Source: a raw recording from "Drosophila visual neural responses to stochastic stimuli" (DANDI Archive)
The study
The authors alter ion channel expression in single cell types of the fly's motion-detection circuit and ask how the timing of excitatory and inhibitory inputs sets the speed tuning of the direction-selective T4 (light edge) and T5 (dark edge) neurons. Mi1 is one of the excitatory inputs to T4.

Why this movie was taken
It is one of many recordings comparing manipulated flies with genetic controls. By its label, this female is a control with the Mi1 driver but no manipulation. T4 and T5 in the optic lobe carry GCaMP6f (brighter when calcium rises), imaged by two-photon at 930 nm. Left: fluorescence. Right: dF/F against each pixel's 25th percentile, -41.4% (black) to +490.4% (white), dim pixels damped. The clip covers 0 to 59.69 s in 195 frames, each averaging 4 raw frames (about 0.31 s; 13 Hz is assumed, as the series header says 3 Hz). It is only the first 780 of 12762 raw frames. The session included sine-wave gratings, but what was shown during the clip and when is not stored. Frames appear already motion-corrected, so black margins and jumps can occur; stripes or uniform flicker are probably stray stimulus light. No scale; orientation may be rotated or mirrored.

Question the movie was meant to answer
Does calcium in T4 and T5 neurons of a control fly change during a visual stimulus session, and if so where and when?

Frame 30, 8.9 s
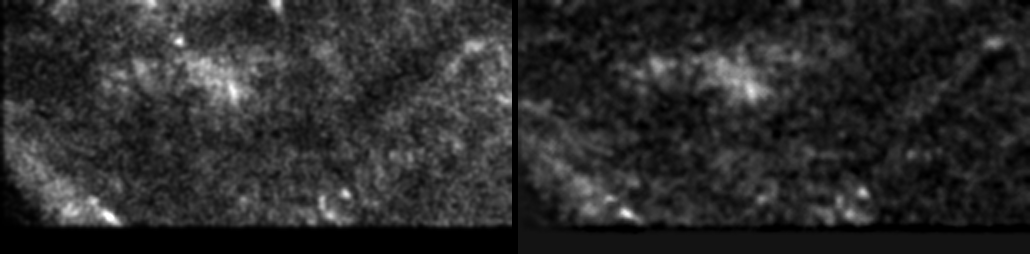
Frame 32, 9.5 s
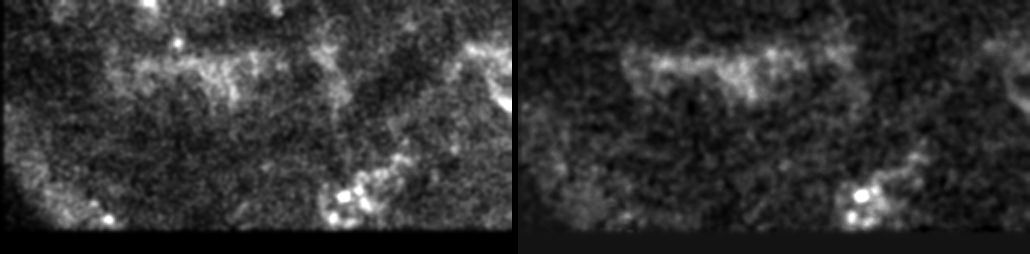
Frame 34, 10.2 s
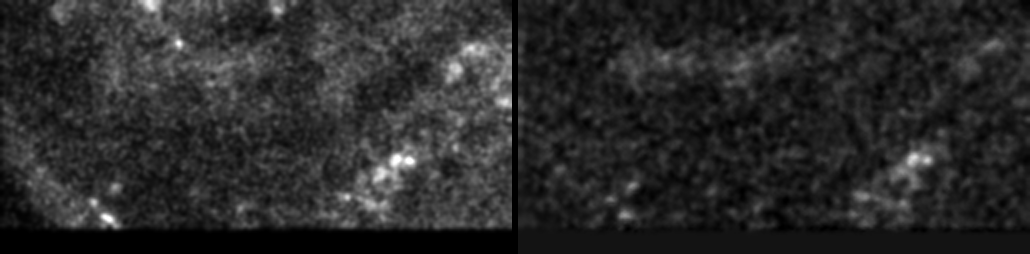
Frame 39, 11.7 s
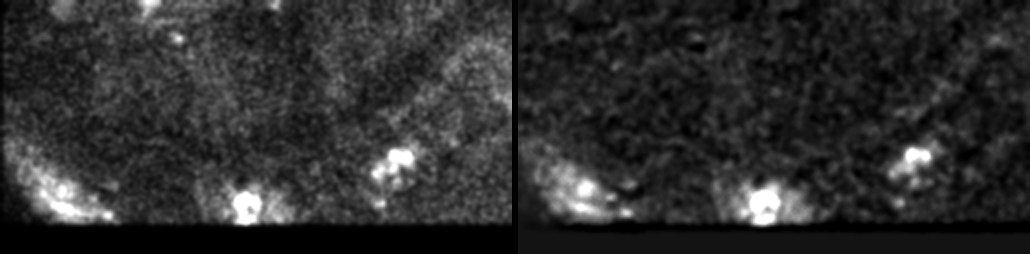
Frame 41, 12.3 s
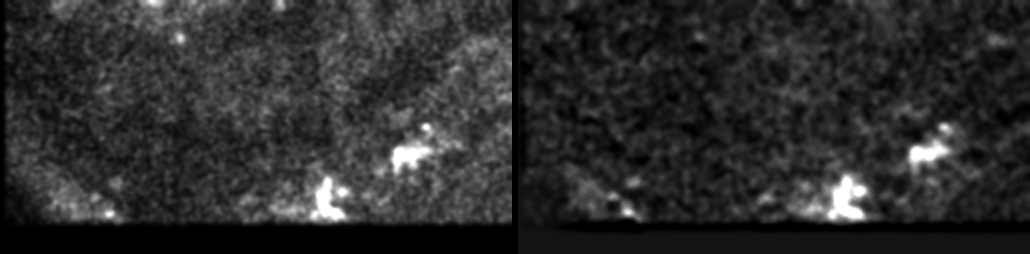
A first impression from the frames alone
The first phase of each strong episode progresses toward the dark gap in all three cycles, although the later sweep reverses. Seen: the central patch leads and the gap-side strip follows in each cycle (8.9 then 9.5 s; 33.5 then 34.2 s; about 58.2 then 58.8 s). The later sweep goes toward the gap in cycle 1 and away from it in cycle 2. A single reversing edge read out retinotopically should reverse both phases. Inference: the first phase may be driven by a separate fixed stimulus, by motion along another axis, or by a fixed latency difference between cell groups. The notes treat each episode as one moving pattern, so this split is not explained.

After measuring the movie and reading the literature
Early motion-cell wave repeats while later wave reverses
In one fly's motion-detecting neurons, three bursts of activity began in much the same order each time, while the later sweep, mostly in other parts of the tissue, ran in opposite directions in the two bursts recorded in full; the full pattern was not shown in the other flies and its cause is unknown.

The decisive tests cannot be run: the stimulus log is missing and only 780 of 12762 raw frames are available. What follows describes one fly, with an inferred cause.

T4 and T5 cells map visual space, and each subtype prefers one direction of motion, so an edge should cross the tissue as a wave and a reversed edge as a reversed wave. The first reader saw only the later half of each episode reverse.

Part of this holds. In 3 of 3 episodes the upper strip beside the dark gap lights 0.44-0.47 s after the centre of the band. Early maps agree in 3 of 3 pairs (rho 0.53-0.63, p at most 0.020 against smooth shifted maps), and in the upper field alone 2 of 3 pairs pass. The late sweep reverses in the one pair available (rho -0.89, p 0.001).

Much limits it. The late sweep runs mostly through other tissue: 5 upper bins can be compared in both sweeps, and 16 bins serve all four maps (early +0.41, late -0.76). The contrast is therefore largely between places, not within cells. The patch also spreads away from the gap in 3 of 3 episodes, and a terminal patch that follows the band by 0.40 s in episode 1 leads it by 0.19 s in episodes 2 and 3. In episode 2 the strip fires once, as the reversed sweep starts at its side, so its lag may be mixed. No third sweep is recorded.

Of 4 other movies opened, 3 were testable and 0 showed both halves: one kept the early order without a demonstrable reversal, the Mi1-slo fly reversed but kept early order in 1 of 3 pairs, and one passed neither test, although its reversal is visible by eye.

Processing is an unlikely sole source. Frame averaging makes lags coarse but cannot reverse an order, and similar tissue shifts outside episodes leave band and strip near quiet level. Check spots do rise up to 1.37x, so some focus or shift effect remains possible.

In most movies background light or mean signal rises near 8, 33 and 57 s. I infer moving light edges: an early component similar each time and a later one that changes direction (about 0.45), or one reversing path seen by different subtypes or layers (about 0.27). Retinotopic, layer-specific terminals are known, and another laboratory starts such recordings with edges in four directions. The source paper could not be opened. What remains new is a modest description in one fly, most likely stimulus order plus known anatomy.

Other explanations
1) One edge path that reverses, seen by different T4/T5 subtypes, layers or eye regions, so that the two phases need not invert together: about 0.27. For: the phases occupy mostly different tissue and nearly touch in cycle 2. Against: the simplest version, where every map inverts, conflicts with positive early correlations in 3 of 3 pairs.
2) Fixed latency difference between cell groups: about 0.1. For: upper-strip lag constant, 0.44-0.47 s. Against: TermL swings from +0.40 to -0.19 s and lower strip from 0.62 to 0.18 s.
3) Indicator kinetics or amplitude: about 0.05. For: lags are about one frame and GCaMP6f is slow. Against: signs survive three thresholds, each on the region's own peak; in cycle 2 the upper strip is as strong as the band yet later.
4) Movement, focus or stray light: about 0.05. For: check spots rise up to 1.37x and shifts reach about 10 px. Against: similar shifts outside episodes give no such response.
5) None of these or mixtures: about 0.08. Overlap of the strip with the reversed sweep in cycle 2 is likely a partial contributor (about 0.4) but cannot explain cycles 1 and 3.

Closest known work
Nearest, PMC8769539 (opened, passages read): GCaMP6f in T4/T5 terminals, retinotopic and layer-specific, mapped with ON and OFF edges in several directions. Same cells and principle; the passages read do not describe an early wave that keeps its order while a later one reverses. 
PMC13211874 (opened, passages): T4/T5 recordings always began with ON and OFF edges in four directions for ROI selection; another laboratory, so only an analogy for the stimulus here. 
PMC5047565 (opened, passages): static layer maps for cardinal and diagonal gratings, not onset order. 
PMC8371135 (opened, passages): T5 inputs and receptive fields, background. 
PMC5582866, PMC7069908: search results only, not opened.
Left as new: one fly's description of a two-phase order, without known stimulus.

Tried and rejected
Withdrawn from my first version: that early order is kept and late order inverted 'in the same cells'; that the pattern repeats in 3 of 4 movies; and that all five movies clearly share one clock. The first check of other flies used windows that could include the sweep; the shorter windows and spatial null of a check replace it. Long windows in the main movie gave rho 0.00 for cycles 1-2 for the same likely reason. The tissue-free corner was too noisy as a light meter. Late peak times by region were not used: many fall on the first frame of the window, the tail of the early phase. A one-way gradient toward the gap was rejected.
Could processing have made it? Averaging 4 raw frames gives 0.31 s steps, so lags of 0.13-0.47 s rest on interpolation and are coarse, but averaging acts equally on all regions and cannot make opposite late orders. Scan delay within a raw frame is under 0.08 s at 13 Hz. One plane hides depth movement. The excerpt gives three episodes, the third cut off. Measurements used the fluorescence panel, not the scaled change panel.

